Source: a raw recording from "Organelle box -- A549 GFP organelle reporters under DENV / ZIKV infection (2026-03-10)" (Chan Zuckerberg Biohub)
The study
Live human lung adenocarcinoma cells (A549), each well carrying one GFP-tagged organelle marker, were imaged in 3D every 6 h on a spinning-disk confocal, in two uninfected wells, one Dengue-infected well and one Zika-infected well per marker. The collection allows organelles and cell shape to be compared across conditions.

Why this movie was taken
It is one of 16 fields from Dengue well C3, not chosen for what it shows. Left: GFP-tagged ACTB, a marker for the actin cytoskeleton, as a maximum projection that may not span the whole cell depth (gamma 0.7, fixed contrast; the brightest parts can saturate). Right: label-free phase, one plane, reconstructed from brightfield. There are 4 frames, at 0, 6, 12 and 18 h after the first; filming began a few hours after virus was added, exact delay and dose not given. Scale 0.353 µm per pixel. No channel reports which cells are infected. Cells can move, divide or detach unseen between frames. Bleaching, drift and focus are uncorrected. Fields of one well may overlap and are not independent replicates.

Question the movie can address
In a well given Dengue virus, what happens over 18 h to the ACTB signal and to the cells' shape, number and appearance in phase, and does it differ from uninfected wells?

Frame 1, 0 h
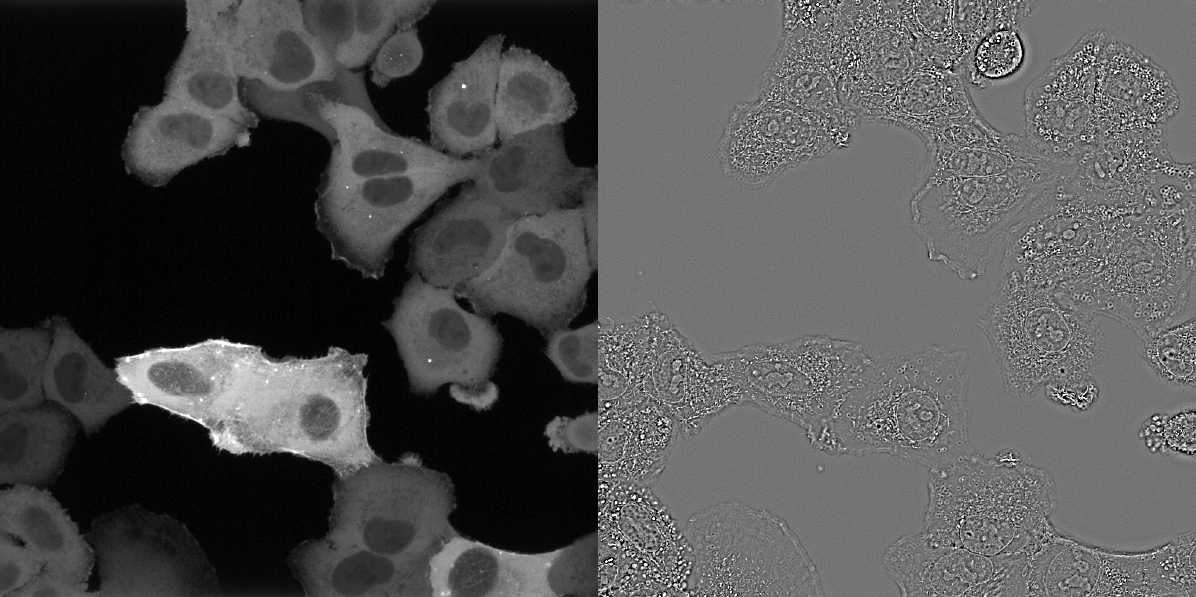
These A549 lung epithelial cells carry GFP on beta-actin, which cycles between soluble monomers and filaments. Filaments polymerising at the membrane push out lamellipodia, while cortical actin and myosin-bearing bundles hold cell shape and pull on neighbours and substrate. Dengue virus replicates on remodelled ER membranes in the cytoplasm (PMC8540793). In an endothelial-type line, infected cells rearranged their actin by one day and lost most stress fibres by three (PMC2930870), and other work links infection to later cell death, so the question is whether shape, adhesion or survival changes here over 18 h.

At this first time point, a few hours after virus was added, most cells are spread and attached in loose islands, with intact nuclei and nucleoli in phase. Much of their ACTB signal is diffuse, probably a large monomer pool plus unresolved filaments, and it is lower in the nuclei. Actin gathers in thin ruffled rims and spiky protrusions at free edges, so these margins look active or recently retracted. Two adjoining cells, and a third in the lower island, have far more ACTB signal, with clear cortical bundles, edge spikes and puncta in the pair; this probably reflects tagged-protein expression, not infection. Threads over their nuclei may be filaments above or below them, merged by projection. One cell in the upper group is rounded, and one at the edge of the field is compact with ACTB-rich blebs at one end, which could mean mitosis, detachment, retraction or death. Nothing here identifies infected cells.

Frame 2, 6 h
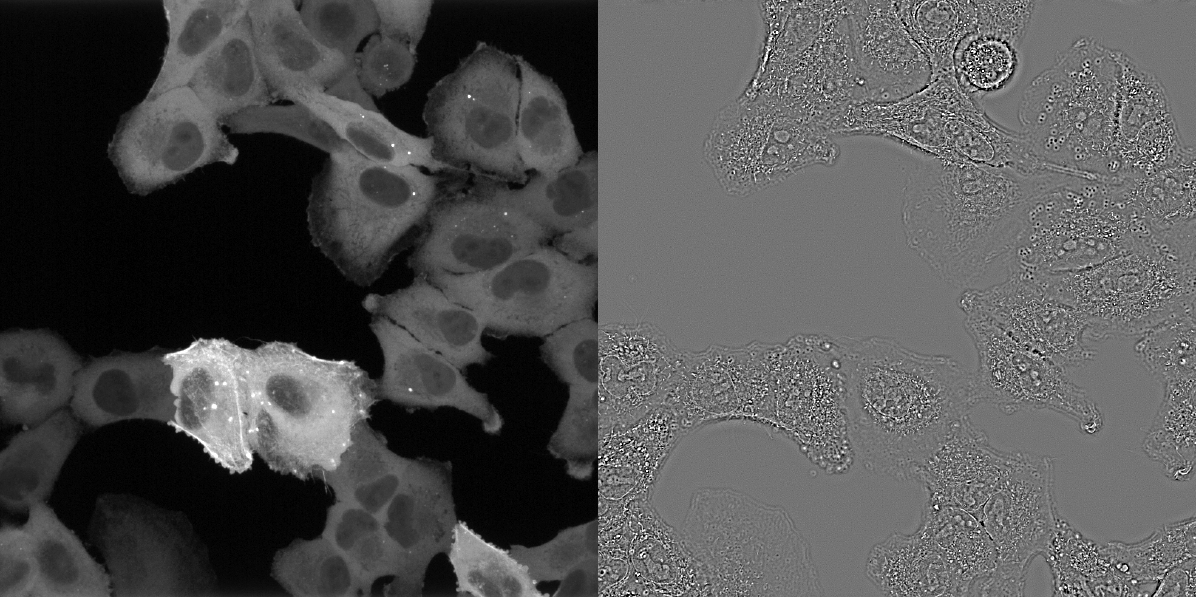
Over these 6 h the cells stay attached and motile and probably divide, with no field-wide loss of adhesion. The left high-ACTB cell has drawn in its broad tapered end by about 17 µm and become compact. An actin-rich border now separates it from its partner, its edge facing the dim neighbour is scalloped, and that neighbour has moved into the vacated space. Actomyosin contraction with release of the trailing end would explain this. The pair also shows more ACTB puncta, a few of them larger, perhaps actin clusters or tagged-protein aggregates.

The lower island now has four clear, smaller nuclei clustered where two large ones lay, which suggests recent divisions, although arrival from below is possible. The third high-ACTB cell beside them has shrunk from a flat sheet to a compact wedge with a knobbly edge. In the upper group, the paired nuclei that seemed to share one cell now lie in separate cells, one spread with a broad, thin lamella and one stretched across the island. In the island beneath, two cells meet along a gapped border where one lay before, probably daughters, though no division was captured.

The blebbed cell at the edge of the field appears to have respread, or been replaced, which weakens death as its explanation. A rounded cell remains in the upper group, now with a nuclear shadow and a thin skirt around it; if it is the same one, it is not in mitosis and is probably starting to spread. None of this yet indicates a Dengue effect.

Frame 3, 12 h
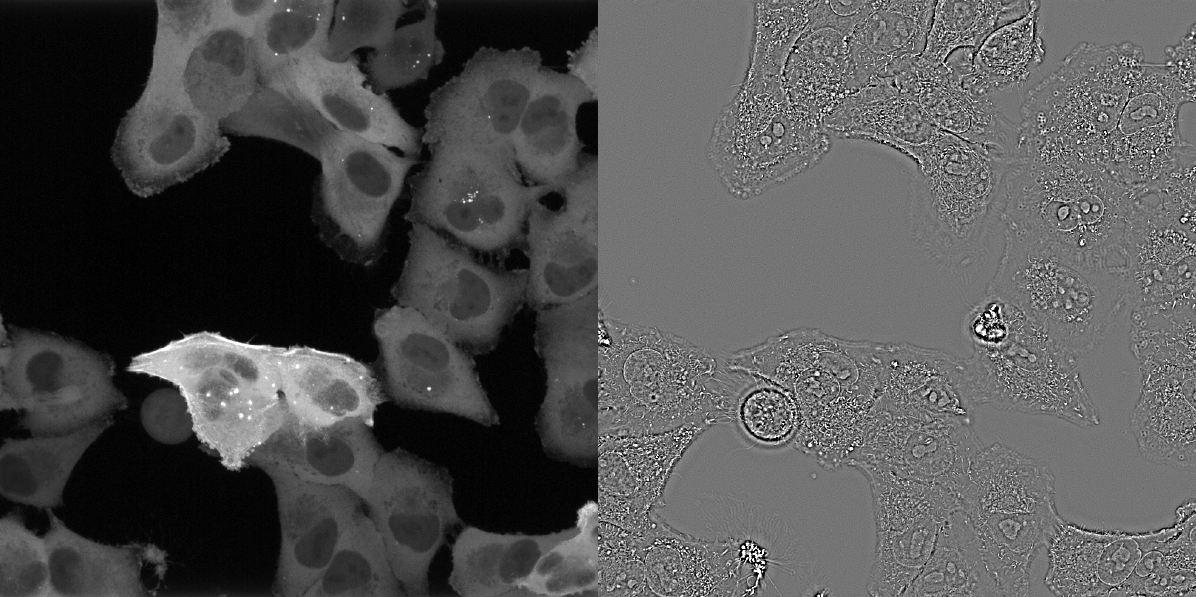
Individual cells now diverge in fate while most of the layer stays spread and attached. The dim cell beside the left high-ACTB cell appears to have rounded into a smooth sphere. Its ACTB is even, with no nuclear shadow, which favours mitotic rounding after nuclear envelope breakdown; the chromosome plate that shows as a dark bar in mitotic spheres of uninfected fields is not seen, so its stage is unclear and detachment is possible. The broad, very dim cell in the lower gap is gone. Within its former footprint lies a shrunken granular body amid fine fibres that radiate over the area it had covered, probably a cell that retracted, left retraction fibres and died; the neighbouring cell has advanced to touch it. A second granular clump, about 13 µm across, sits on the corner of an island-edge cell and could be a dead-cell remnant.

The high-ACTB pair has remodelled again: the left cell has re-extended a taper by about 12 µm, the actin bundle along its straight border with its partner is gone although a small gap still separates them, and bundles line their shared free edge, suggesting tension is now carried there. The puncta in the pair are now larger. Extra nuclear shadows suggest overlap or multinucleation. One dim cell in the opposite island has also gained a cluster of bright puncta beside its nucleus.

The upper rounded cell seems to have respread, so it was probably viable. One or two deaths in a field cannot be assigned to Dengue.

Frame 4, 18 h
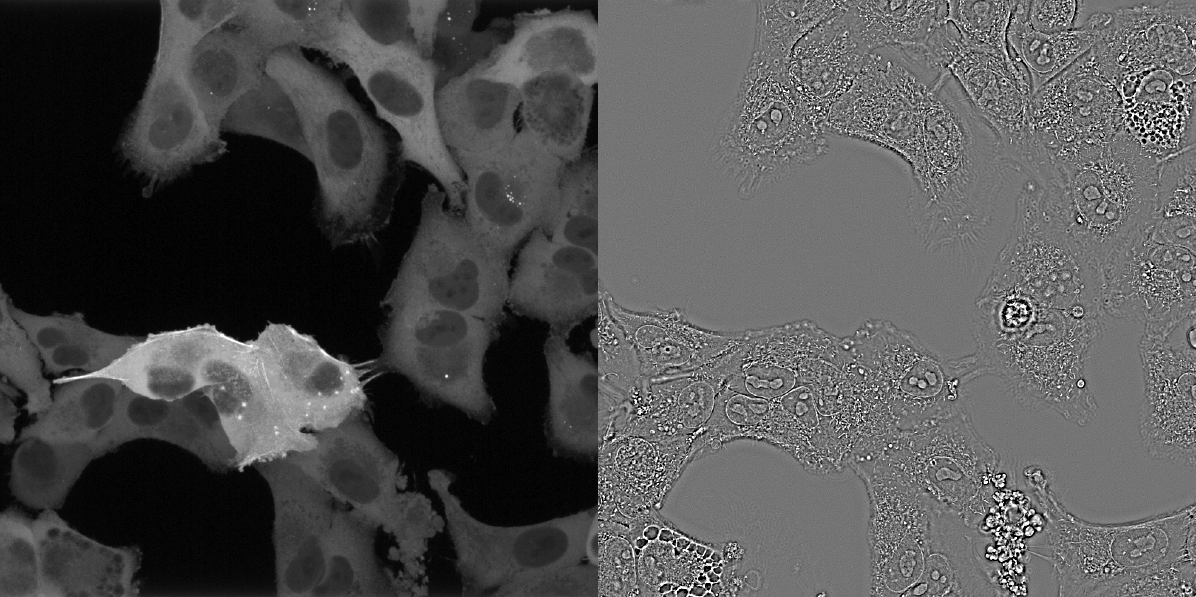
Survival and damage now diverge more clearly, though most cells stay spread and motile. The smooth sphere beside the high-ACTB cell is gone, and flat, dim cells with several intact nuclei occupy its place. This supports mitosis followed by respreading, although division was not captured and neighbours may have moved in.

At the lower island's edge, a previously spread cell is probably the one now broken into a cluster of blebs that still carry ACTB. This resembles apoptosis, in which actomyosin contraction drives blebbing. Two other cells, at opposite ends of the field, now contain crowded large vacuoles in phase that were absent 6 h earlier, and ACTB is excluded from them as round holes in both cells, most clearly in the lower one. That lower cell is the one that had reached the shrunken remains, of which little is left. The vacuoles could be swollen endolysosomes, macropinosomes, dilated ER or, there, taken-up debris. Dengue raises ER stress in A549 cells by about 24 h (PMC2045667), and Zika causes ER-derived vacuoles in other cells (PMC9555206), but nothing here shows their origin.

The high-ACTB pair keeps remodelling: the left cell's tail lengthens by about 26 µm into a thread under 2 µm wide, their shared edge becomes notched, and taut fibres bridge the right cell to its neighbour, probably retraction fibres.

Another field of this well also holds vacuolated and dead-looking cells at this time, a third does not, and no similar vacuolated or blebbing cell appears in the three uninfected fields examined. That fits a Dengue effect, but so few cells, with infection unmarked, cannot establish it.

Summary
A549 cells use cortical actin, protrusions and contractile bundles to spread, migrate and hold neighbours. Dengue replicates on ER membranes and could disturb this balance, but infection is unmarked here. At 0 h most cells are spread in loose islands with largely diffuse ACTB and actin-rich edges. By 6 h the left cell of a high-ACTB pair has drawn in its tapered end and formed an actin-rich border with its partner, and the lower island has gained nuclei, probably by division. By 12 h the taper has re-extended, the border's actin bundle has gone and bundles line the free edge. By 18 h the cell trails a long, thin tail and fibres bridge its partner to a neighbour. A smooth sphere at 12 h is replaced by flat cells at 18 h, which suits mitosis and respreading, though division was not captured. One broad, dim cell is lost between 6 and 12 h, probably leaving a granular remnant within its old footprint. At 18 h one cell is broken into blebs and two are strongly vacuolated. Most cells remain attached and remodelling throughout.

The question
The movie answers this partly. Across all four frames ACTB stays mostly diffuse and varies strongly between cells, with no field-wide collapse; the typical in-cell signal falls about 13%. It falls 8 and 13% in two other fields of this well, and changes by -6 to +2% in three uninfected fields from two wells, a small difference that expression, spreading or bleaching could explain. Shape changes are local and no layer-wide rounding or detachment develops. Cells cover 57% of the field at 0 h and 65% at 18 h, so the layer still expands. Coverage rises from 40 to 50% and 53 to 71% in the other Dengue fields and from 52 to 73%, 54 to 65% and 48 to 75% in the uninfected ones, overlapping ranges. The clearest contrast is in phase at 18 h: vacuolated and dying cells appear here and in one of the two other Dengue fields, but no comparable cells appear in the three uninfected fields at that time. This is compatible with infection, but the cells are few, fields of one well are not independent, and infection labelling and matched counts from independent wells are needed.

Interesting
1. Two distant cells contain crowded vacuoles at 18 h, with matching ACTB-free holes in both, and one more such cell appears in another field of the same well. Vacuolation is fairly certain; its origin is not. Swollen endolysosomes, macropinosomes or dilated ER are possible, and the lower cell may have taken up the remains it touched at 12 h. LAMP1, ER and dextran labels, with viral NS3 or dsRNA staining, would separate these and test the link to infection.

2. A granular clump on the corner of an island cell at 12 h is matched at 18 h by a round body of the same size, about 13 µm across, roughly 11 µm away and against that cell's nucleus. The cell may be engulfing a dead neighbour's remains, as airway epithelial cells can do (PMC7448217). I am unsure, since the body could lie on top or be a different object. Frequent z-stacks with a pH-sensitive corpse dye would test uptake.

3. ACTB puncta in the high-ACTB pair are largest at 12 h and smaller again at 18 h, while a dim cell in the opposite island gains a cluster beside its nucleus at 12 h and keeps it. Puncta also occur in uninfected cells, so they are not specific to infection. They could be actin-rich structures or tagged-protein aggregates. Phalloidin and FRAP across expression levels would distinguish these.

